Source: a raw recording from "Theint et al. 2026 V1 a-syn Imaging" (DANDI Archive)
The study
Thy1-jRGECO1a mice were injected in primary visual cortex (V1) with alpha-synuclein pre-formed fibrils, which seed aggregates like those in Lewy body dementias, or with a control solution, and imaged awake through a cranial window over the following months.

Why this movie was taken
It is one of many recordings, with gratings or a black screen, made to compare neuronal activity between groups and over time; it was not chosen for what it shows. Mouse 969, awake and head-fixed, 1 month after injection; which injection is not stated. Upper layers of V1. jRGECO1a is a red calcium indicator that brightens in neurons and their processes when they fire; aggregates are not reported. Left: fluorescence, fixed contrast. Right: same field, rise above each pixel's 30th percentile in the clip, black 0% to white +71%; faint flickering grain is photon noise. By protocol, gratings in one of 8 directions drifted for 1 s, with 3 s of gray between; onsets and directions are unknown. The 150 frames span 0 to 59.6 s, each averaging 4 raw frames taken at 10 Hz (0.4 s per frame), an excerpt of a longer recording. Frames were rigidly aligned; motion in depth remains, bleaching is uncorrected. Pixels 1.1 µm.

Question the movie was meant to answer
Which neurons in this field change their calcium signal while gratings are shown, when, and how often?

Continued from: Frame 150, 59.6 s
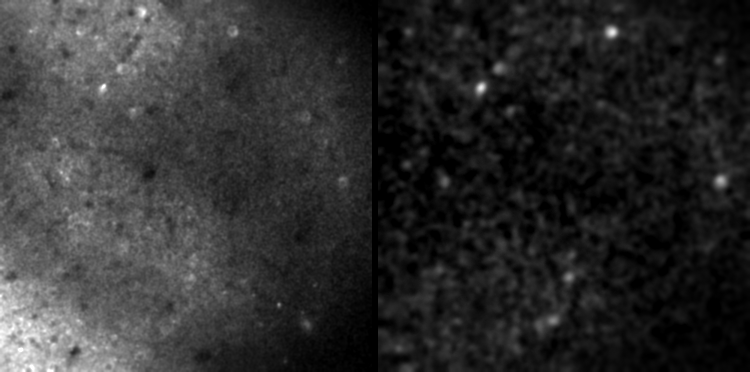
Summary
Neurons in upper V1 load calcium when they spike. jRGECO1a reports this in somata, dendrites and axons, and its signal decays as pumps clear the calcium. Over 59.6 s, small changing sets of cells took turns in short bouts, with quiet spells between. Two kinds of activity overlap. One keeps a 4.0 s rhythm, the period of the grating protocol: the neuropil rises on average about 6% above its mean near 3.2, 7.2, 11.2 s and so on, and a few cells rise with it. The rest, including the largest neuropil rise, at 41.2 s, and the joint bout at 25.6 s, falls between these times and is probably arousal or internally generated activity. The 4 s component explains only about a fifth of the variation in the neuropil. It is also present in grating recordings from two other mice, and absent in two recordings of this mouse before a black screen months later.

Fieldwide losses within 0.4 s are compatible with real calcium clearance, because the signal halves in 0.11 to 0.18 s in Thy1-jRGECO1a mice under anaesthesia [PMC6181368]. The resting somata stay sharp and a fixed bright spot does not follow the neuropil. Clear movement is limited to a single frame, at 4.8 s, with slight movement in a few others.

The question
Which cells, when and how often: about 160 places in the field showed at least one clear bright bout. Some may be neurites rather than somata. The median was two bouts; a third showed one and about a third four or more.

About 20 of these places were clearly locked to the 4 s cycle, against none or one in the black-screen recordings. The best example is the upper source, which rose in nearly every one of 15 cycles, by 47 to 67% in the first six and 20 to 56% later. It was weak at 31.2 and 43.2 s and late or absent at 47.2 s. A far-side soma joined in the first six cycles and again at 59.2 s, but not clearly between, and a mid-field soma did so in about half.

The most active cell was not locked. One mid-field neuron stood above 25% for about a quarter of the clip, mainly at 1.6 to 5.6, 16.4 to 20.4, 28.4, 49.6 to 50.0 and 55.2 to 58.0 s. Another neuron fired at 8.4, 11.2, 41.2 and 42.8 s.

Stimulus onsets and directions are missing, so grating drive is inferred from the period, and tuning cannot be measured. Arousal timed to the gratings could contribute. The movie says nothing about the injection's effect.

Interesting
1. The upper source answers almost every cycle although directions varied between trials by protocol. It could be a broadly tuned neuron, or a dendrite receiving mixed input; its bright core is only about 7 µm wide, with a fainter extension and no ring. High confidence in the 4 s locking, low on cell type. Test with stimulus logs, direction tuning and volumetric imaging.

2. A tiny spot in the lower far-side field stays visible throughout and barely follows the neuropil, dimming by about 40% only when the tissue moved at 4.8 s. It could be indicator trapped in lysosomes, reported for jRGECO1a in V1 [PMC4846379] and in Thy1-jRGECO1a mice [PMC6181368], or autofluorescent lipofuscin. Its steadiness is fairly certain, its identity a guess. Test by spectral imaging and LAMP1 staining, with phospho-synuclein staining as a separate check.

3. A hooked process carried calcium along its length at 26.0 s and was lost by 26.4 s. It could be a dendrite invaded by back-propagating spikes or a local dendritic event; in layer 5 cells of awake mouse V1, tuft calcium signals are mostly widespread and coupled to the soma [PMC6974354]. Moderate confidence that it is a neurite, low on mechanism. Test with fast volumetric imaging of soma and dendrite together.

